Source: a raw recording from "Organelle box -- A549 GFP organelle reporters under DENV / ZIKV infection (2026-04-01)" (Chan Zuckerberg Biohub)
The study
Live human lung adenocarcinoma cells (A549), each well carrying one GFP-tagged organelle marker (SEC61B, TOMM20, EEA1 or CLTA), were imaged in 3D on a spinning-disk confocal, in wells left uninfected or given dengue or Zika virus.

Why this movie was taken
It is one field of many in a collection that follows organelles over time with and without infection. Nobody chose it for what it shows, and it may be uneventful. This is a dengue well (C4). Left panel: GFP-tagged EEA1, a marker for early endosomes, as a maximum projection that may not span the whole cell depth; gamma 0.7, fixed contrast, and the brightest parts can saturate. Right panel: label-free phase of the same field, one plane, reconstructed from brightfield. Scale 0.352 µm per pixel, about 210 µm per panel. Only 4 frames, at 0, 6, 12 and 18 h after the first; filming began a few hours after virus was added (exact time and dose not given). No channel reports which cells are infected. Cells can move, divide or detach unseen between frames. Bleaching, drift and focus are not corrected.

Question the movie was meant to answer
Do the EEA1-GFP signal and the cells' number, shape or arrangement change over 18 h in a dengue-exposed well, and if so, how and when?

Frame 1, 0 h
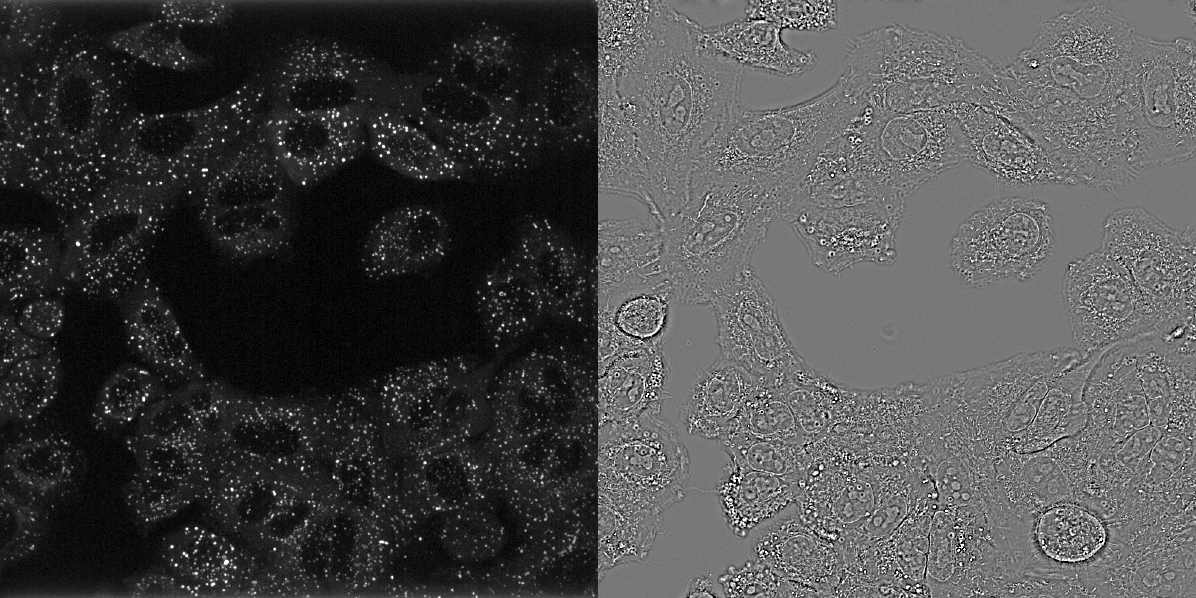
These A549 cells carry EEA1-GFP, which marks the early endosomes, where cargo taken in from the surface is first sorted toward recycling or degradation. EEA1 is a Rab5 effector that binds the lipid PI3P and tethers endosomes so that they fuse; it cycles between membrane and cytosol, so bright puncta report the membrane-bound pool and the faint haze around them probably the soluble pool. In other work, dengue virus enters mainly by clathrin-mediated endocytosis, passes through Rab5-positive endosomes, fuses from acidified compartments and then replicates on ER membranes. The experiment asks whether the endosomes, or the cells themselves, change as infection could progress.

At this first time point the cells look largely healthy. They form spread, adherent sheets around a cell-free gap that holds one isolated cell, with intact nuclei and nucleoli in phase. Nearly every cell has many separate puncta scattered through the cytoplasm and excluded from the nucleus, as expected of a working early endosome population. Cells differ already: two neighbours bordering the gap have larger, brighter puncta than the isolated cell, perhaps from differing expression or endosome fusion. Two cells are rounded; the larger is probably in mitosis, while the smaller could be dividing or detaching. Nothing here identifies an infected cell.

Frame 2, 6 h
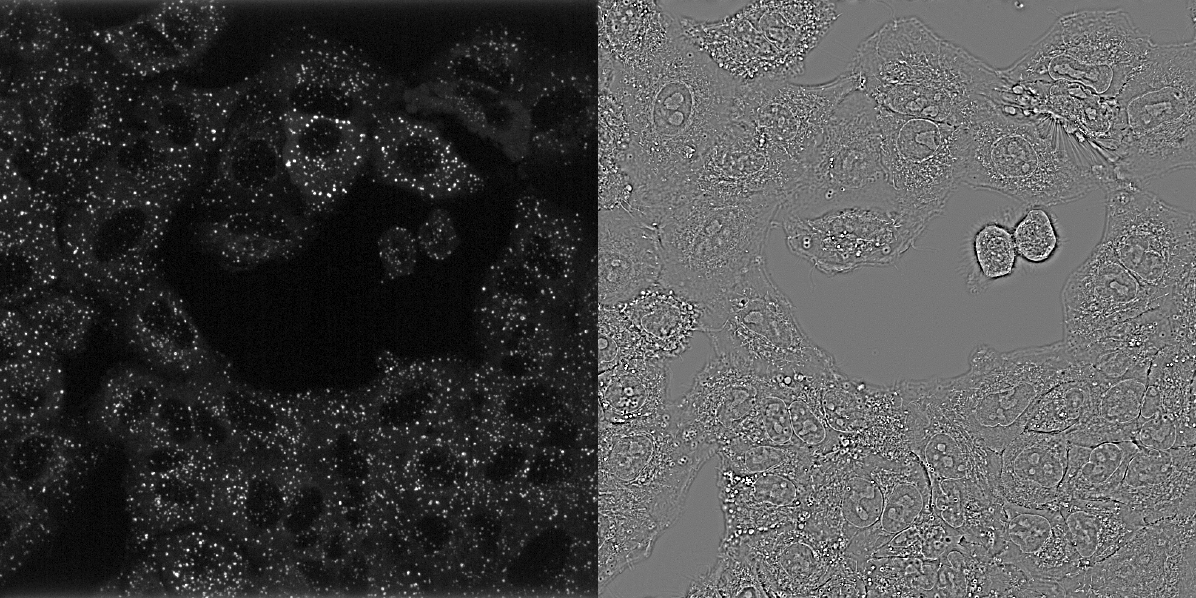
Over these 6 h the cells mostly keep growing and moving, and most keep a working early endosome population. The isolated cell in the gap has almost certainly divided: two small, rounded cells now sit side by side in its place, still touching. Each carries about 20 EEA1 puncta, so the daughters inherited similar shares, as roughly random partitioning would give. The large round cell in the lower sheet has probably divided too: two matched, flat cells with neighbouring nuclei fill its place, though the division itself fell between frames. The smaller rounded cell has flattened again around one nucleus, so it neither died nor visibly divided here; it may have been a daughter still respreading.

One cell at the upper right behaves differently. At the start it was broad and flat, with many bright puncta. It has shrunk into a wrinkled body trailing retraction fibres that mark its former edge, and its EEA1 is mostly a diffuse haze with fewer, dimmer puncta. EEA1 may have left the membranes as the cell lost PI3P or began to die; dengue injury is possible, but so is ordinary detachment. The two neighbours with large puncta keep them, so that difference predates this interval. No field-wide endosome change appears.

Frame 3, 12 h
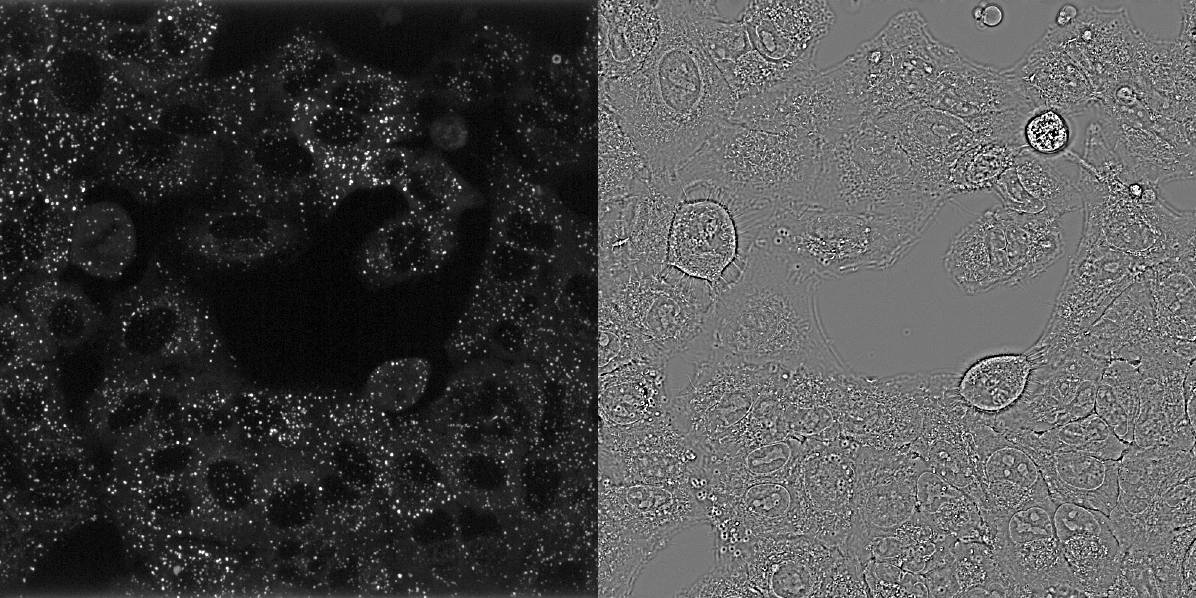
The survivors keep proliferating and spreading while one cell appears to be dying. The two daughters in the gap have respread as a flat pair: their nuclei lie pressed together, EEA1 puncta gather mostly on the far side of each, and the pair now touches the upper sheet. The left large-puncta cell has spread along the margin and keeps its bright endosomes. Where its right neighbour lay are now two smaller cells, perhaps from division, though crowding makes lineage uncertain.

Two other cells have rounded up, both on retraction fibres. The larger, on the left, is almost certainly in metaphase: its EEA1 haze fills the cell except for a straight bar about 15 µm long, where the aligned chromosomes exclude it. It shows few, mostly dim puncta. The lower one, at the gap's edge, has haze without a clear nuclear gap, fitting mitosis less certainly, and keeps many puncta. In other work, Rab5-positive endosomes become fewer as mitosis progresses (PMC4756281), which could explain the first cell, but these projections may miss part of a tall, rounded cell.

The shrunken cell has probably become the compact, granular ball nearby, with diffuse EEA1, almost no puncta and small blebs or fragments around it. This supports death over simple detachment, but not dengue as its cause. Elsewhere, endosomes remain punctate.

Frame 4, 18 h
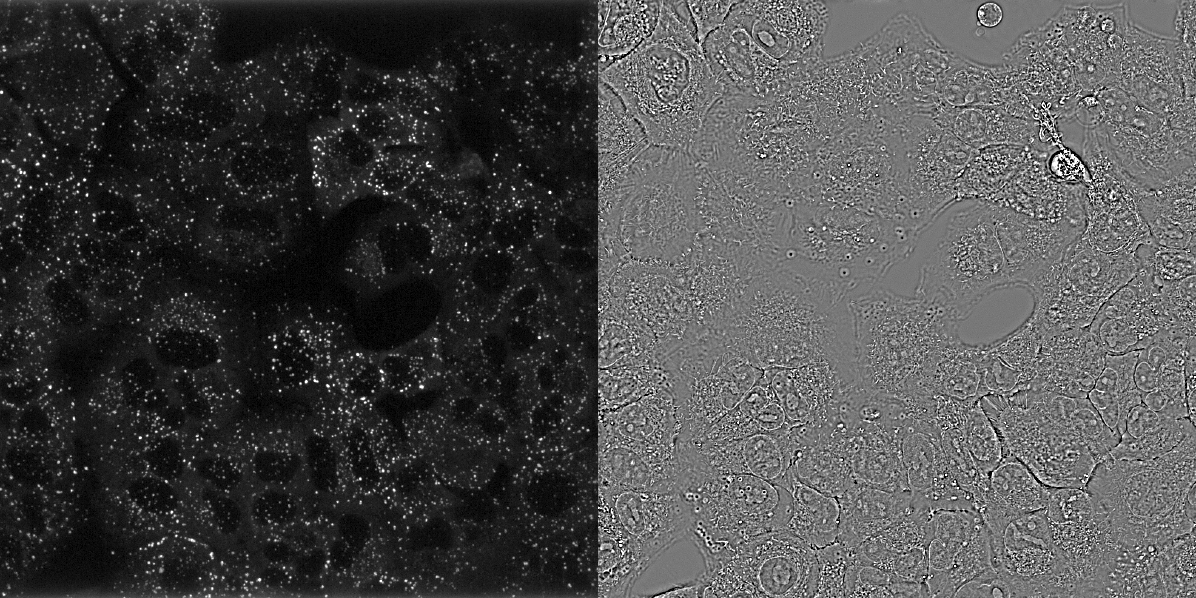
The sheet is closing its gap while its cells keep dividing. Cells from the margins have spread inward and the gap's daughters, their nuclei still side by side, have joined the right-hand sheet, leaving two small openings. Bare substrate falls from about 11% to 5% of the field. A cell with large perinuclear EEA1 puncta now occupies formerly bare ground, and the thin cytoplasm around it holds few endosomes, as expected of flat lamellae. Both rounded cells are gone. Two small, flat cells sit side by side where the lower one was, each with puncta outside a dark nucleus, so it probably divided; flat cells also fill the metaphase cell's place, as mitotic exit would leave them.

A large cell at the upper left is probably entering mitosis: its chromatin has become coarse and clumped, and EEA1 haze now partly fills its formerly dark nuclear area, suggesting that the nuclear barrier is opening or the cell is thickening.

The dying cell has collapsed further into a small refractile remnant with trailing fragments; the remnant still holds diffuse EEA1 but few puncta, fitting death of unknown cause.

Elsewhere EEA1 stays punctate, with puncta density and typical brightness nearly unchanged. Growth and crowding outweigh loss, with no field-wide endosome collapse or cell death; without an infection reporter, this cannot show whether dengue changed endosomes in individual cells.

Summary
EEA1, recruited by Rab5 and PI3P, tethers early endosomes that sort cargo taken in from the cell surface. Its puncta report the membrane-bound pool, while the haze probably includes cytosolic EEA1. At 0 h, nearly every A549 cell holds many puncta outside its nucleus, and the sheets border a large gap. By 6 h, the isolated cell in the gap has almost certainly divided into two daughters with similar shares of endosomes, and a matched pair replaces a large rounded cell. Another cell, flat and rich in puncta at 0 h, has shrunk onto retraction fibres with mostly diffuse EEA1. By 12 h, the daughters have respread, one cell stands in metaphase, a second has rounded, and the shrunken cell has probably become a granular ball. By 18 h, a small flat pair replaces the second rounded cell, another cell is probably entering mitosis, and a refractile remnant fits the shrunken cell's death. Spreading, migration and division have nearly closed the gap, while most cells keep a punctate early endosome population.

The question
The movie answers this partly. The cells' arrangement clearly changes: bare substrate falls steadily, from about 22% of the field to 16, 11 and 5%. Cell number appears to rise, supported by pairs at 6 and 18 h and by mitotic figures, although cells also migrate and crowding prevented a reliable count. Shape changes are local: rounding, respreading and one apparent death from 6 h onward. EEA1 stays punctate, at 67 to 70 puncta per 1000 µm² of cell-covered area with unchanged typical brightness, so no field-wide endosome change is seen within the limits of focus and incomplete depth. Three uninfected fields of the same experiment also fill in, and between them show rounded mitotic cells and granular, dying-looking bodies, so these events do not point to dengue. Puncta density rises slightly by 18 h in those uninfected fields (to 70 to 73) and falls in two other dengue fields (to 57 and 59), but the dengue fields end more crowded and are few. Without an infection reporter, no change can be assigned to dengue, and an effect in individual cells cannot be excluded.

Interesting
1. The metaphase cell at 12 h shows bright EEA1 haze, excluded only by the chromosomes, and few, dim puncta; the other rounded cell keeps many. Mitotic loss of EEA1 from membranes could explain this, but incomplete depth could too. An uninfected field holds a similar metaphase cell with many puncta, so loss is not a rule. Confidence is high for metaphase, low for release. Full-depth imaging every few minutes with DNA and PI3P reporters would test it.

2. The shrunken cell has mostly diffuse EEA1 at 6 h, before it appears as a ball at 12 h. Because it held many bright puncta at 0 h, low expression is an unlikely reason. In other work, removing PI3P quickly releases EEA1 from endosomes (PMC8946653), so PI3P loss might accompany early death, though focus could contribute. Confidence is moderate for the change, low for the cause, from one cell. A PI3P probe, caspase and membrane-integrity dyes and later viral-antigen staining would help.

3. Two neighbours have puncta about twice as bright as the field's typical ones at 0 and 6 h, and cells with bright puncta still occupy that margin at 12 and 18 h, perhaps as their descendants. Their haze is brighter too, which favours higher EEA1-GFP expression, though more endosome fusion could add to it. Confidence is high for the difference, low for the cause. Measuring total EEA1 and Rab5 per cell, with lineage tracking, would separate these.

